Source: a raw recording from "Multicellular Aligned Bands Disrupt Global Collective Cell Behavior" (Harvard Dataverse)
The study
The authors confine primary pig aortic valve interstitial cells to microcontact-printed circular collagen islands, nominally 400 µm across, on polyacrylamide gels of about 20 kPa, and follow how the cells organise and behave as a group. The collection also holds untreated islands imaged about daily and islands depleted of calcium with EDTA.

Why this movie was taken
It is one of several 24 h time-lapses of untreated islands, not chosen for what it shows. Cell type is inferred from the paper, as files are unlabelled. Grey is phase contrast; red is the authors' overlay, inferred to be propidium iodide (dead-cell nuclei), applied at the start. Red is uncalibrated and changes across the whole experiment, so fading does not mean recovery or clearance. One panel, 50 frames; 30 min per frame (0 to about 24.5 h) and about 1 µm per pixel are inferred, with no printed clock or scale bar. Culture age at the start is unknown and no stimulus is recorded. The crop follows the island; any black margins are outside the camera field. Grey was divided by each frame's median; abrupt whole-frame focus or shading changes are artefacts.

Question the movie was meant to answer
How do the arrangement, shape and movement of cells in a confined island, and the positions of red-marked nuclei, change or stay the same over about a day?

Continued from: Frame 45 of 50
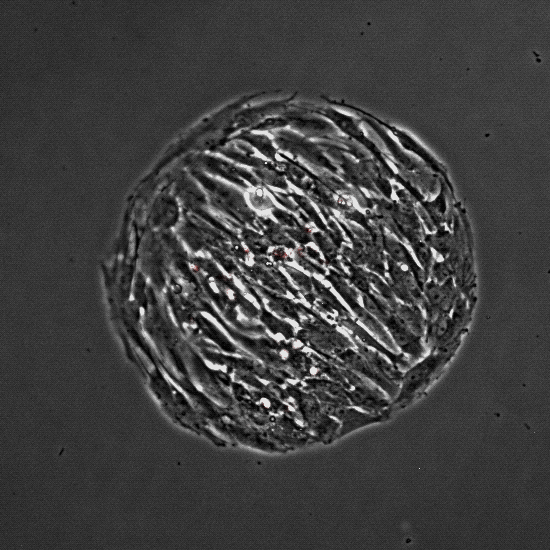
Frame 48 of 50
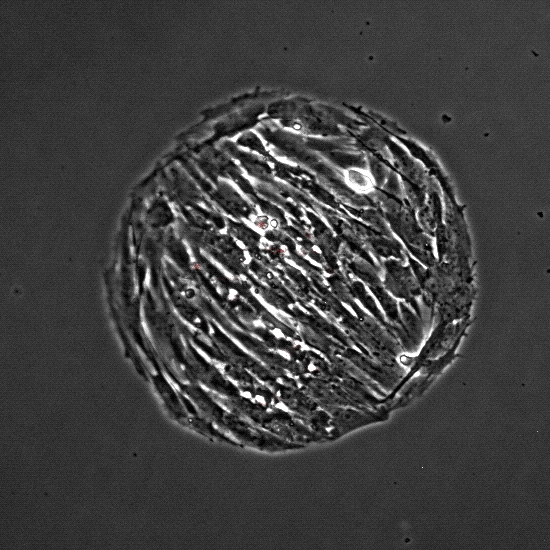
The colony completes a probable division, starts another and re-forms tension lines while the diagonal band holds. The large rounded cell left of the upper interior becomes a bright, lobed pair within half an hour, and by frame 47 has flattened among its neighbours, the pace of cytokinesis and respreading. In the upper-right interior, a spindle rounds into a bright ring only in the last half hour, its tails still attached, probably entering mitosis.

The shrunken cluster right of centre leaves its site by frame 46, when a similar propidium-iodide-marked cluster appears beside the dividing cell, nearly a fifth of the island's width away, then drifts about 35 µm farther inward. If they are the same, it is a loose body. Its propidium iodide signal rises several-fold within an hour to approach that of the central dead nuclei, while the other marked nuclei do not brighten, so its membrane has probably just failed: a new death beside a division.

Dark strands sharpen inside the upper-left and lower-right rims, with band spindles ending against them at steep angles. These are probably contractile seams between interior and rim cells, though sharper focus may contribute. The central marked nuclei barely move.

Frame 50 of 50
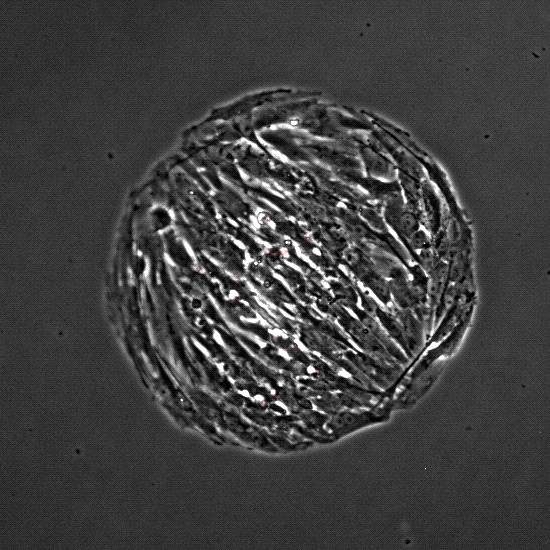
The colony ends the day still remaking individual cells within a stable diagonal band. The rounded upper-right cell loses its ring within half an hour, leaving a short dark neck with a bright spot at its end. By frame 50 only flat cells with curved borders remain. That pace fits cytokinesis and respreading, and the neck may be an intercellular bridge, but two daughters are not distinct.

The tension lines diverge. The lower-right strand grows longer and straighter as a small round body at its end vanishes, with spindles still fanning onto it, probably focusing their pull there. The upper-left strand breaks up while cells outside it form a small step. A dark, vacuole-like body near the left rim gains a bright border early and persists; it may be a vacuole or a fluid pocket.

The propidium-iodide-marked cluster left of centre now stays put, as do the central nuclei. Across the day, individual cells rounded, spread and slid, while the circular rim, the interior axis and the mostly interior dead remnants largely persisted.

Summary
Valve interstitial cells confined on collagen form a contractile sheet. Rim cells align along the boundary, while interior spindles share one diagonal axis that stays within a few degrees from 0 to 24.5 h, and the alignment tightens. Within this fixed pattern cells keep moving. Rim cells stream away from the band's upper-left end in two directions for most of the day, counterclockwise down the left side and clockwise over the top, with features travelling roughly 10–20 µm per hour. Interior cells slide past each other along the band, at times in opposite directions (5–8.5 h), apparently dragging some dead nuclei.

A rim cell rounded and paired at 5 h, and its daughters respread along the edge by 6 h. Likely divisions followed, including a well-resolved one in the lower-left interior at 20–22 h.

The upper-right rim withdrew by 11.5 h and refilled by 13 h. The lower notch fluctuated early, then slowly filled from about 12 h, losing more than half its depth. Dark strands came and went inside the upper-left rim from about 4 h and the lower-right rim from about 12 h, probably focusing tension. One weakly attached round cell, followed from about 12 h, fragmented by 22 h. A body that is probably its remnant then brightened with propidium iodide, so probable death occurred alongside division.

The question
The movie answers partly. Arrangement is clear: circumferential rim cells and a diagonal interior band persist in frames 1, 15, 27, 37 and 50. Shape is dynamic but local, with cells rounding and respreading within 0.5–1 h (frames 11–13, 42–45). Movement is organised but not a rotation of the whole sheet: the opposing rim streams nearly cancel, leaving an average turn of only several degrees over the day.

Propidium-iodide-marked nuclei start mostly interior. Central and lower ones stay within roughly 20 µm of their sites to the end, reappearing there after the signal drops out at 10–12 h, while a few travel. Apart from the body at 22–24 h, later deaths cannot be mapped, because the signal is uncalibrated and depends on focus. One island cannot establish what is typical; another untreated island (13-1) drifted counterclockwise around its whole rim, so the split stream is not universal.

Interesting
1. The strands and spindle convergence lie at the two ends of the diagonal band, where the orientation field has one +1/2 defect each, early, midway and late. Two such defects are expected for spindle-shaped cells in a small disc (PMC8767198), and in myoblast sheets flows at +1/2 defects reveal contractile behaviour, with some defects held stationary by matrix (PMC10019763). Location is fairly certain. That these defects drive the split rim stream or concentrate stress here is a guess. Traction microscopy, phospho-myosin staining and myosin inhibition would test it.

2. Cells divide in a confluent island without clear area growth. The sheet may crowd, thicken or lose cells. Several divisions are convincing, but the balance is unknown. Nuclear-labelled tracking with confocal height measurement would settle it. The island spans about 375 pixels, against a nominal 400 µm, so the inferred scale of about 1 µm per pixel is consistent.

3. Many dead nuclei keep their places for a day while rim cells stream past. They may be trapped beneath or inside neighbours rather than cleared. Persistence is fairly certain and the mechanism is not. Membrane-labelled confocal imaging with pH-sensitive dead-cell labels could distinguish trapping from engulfment.

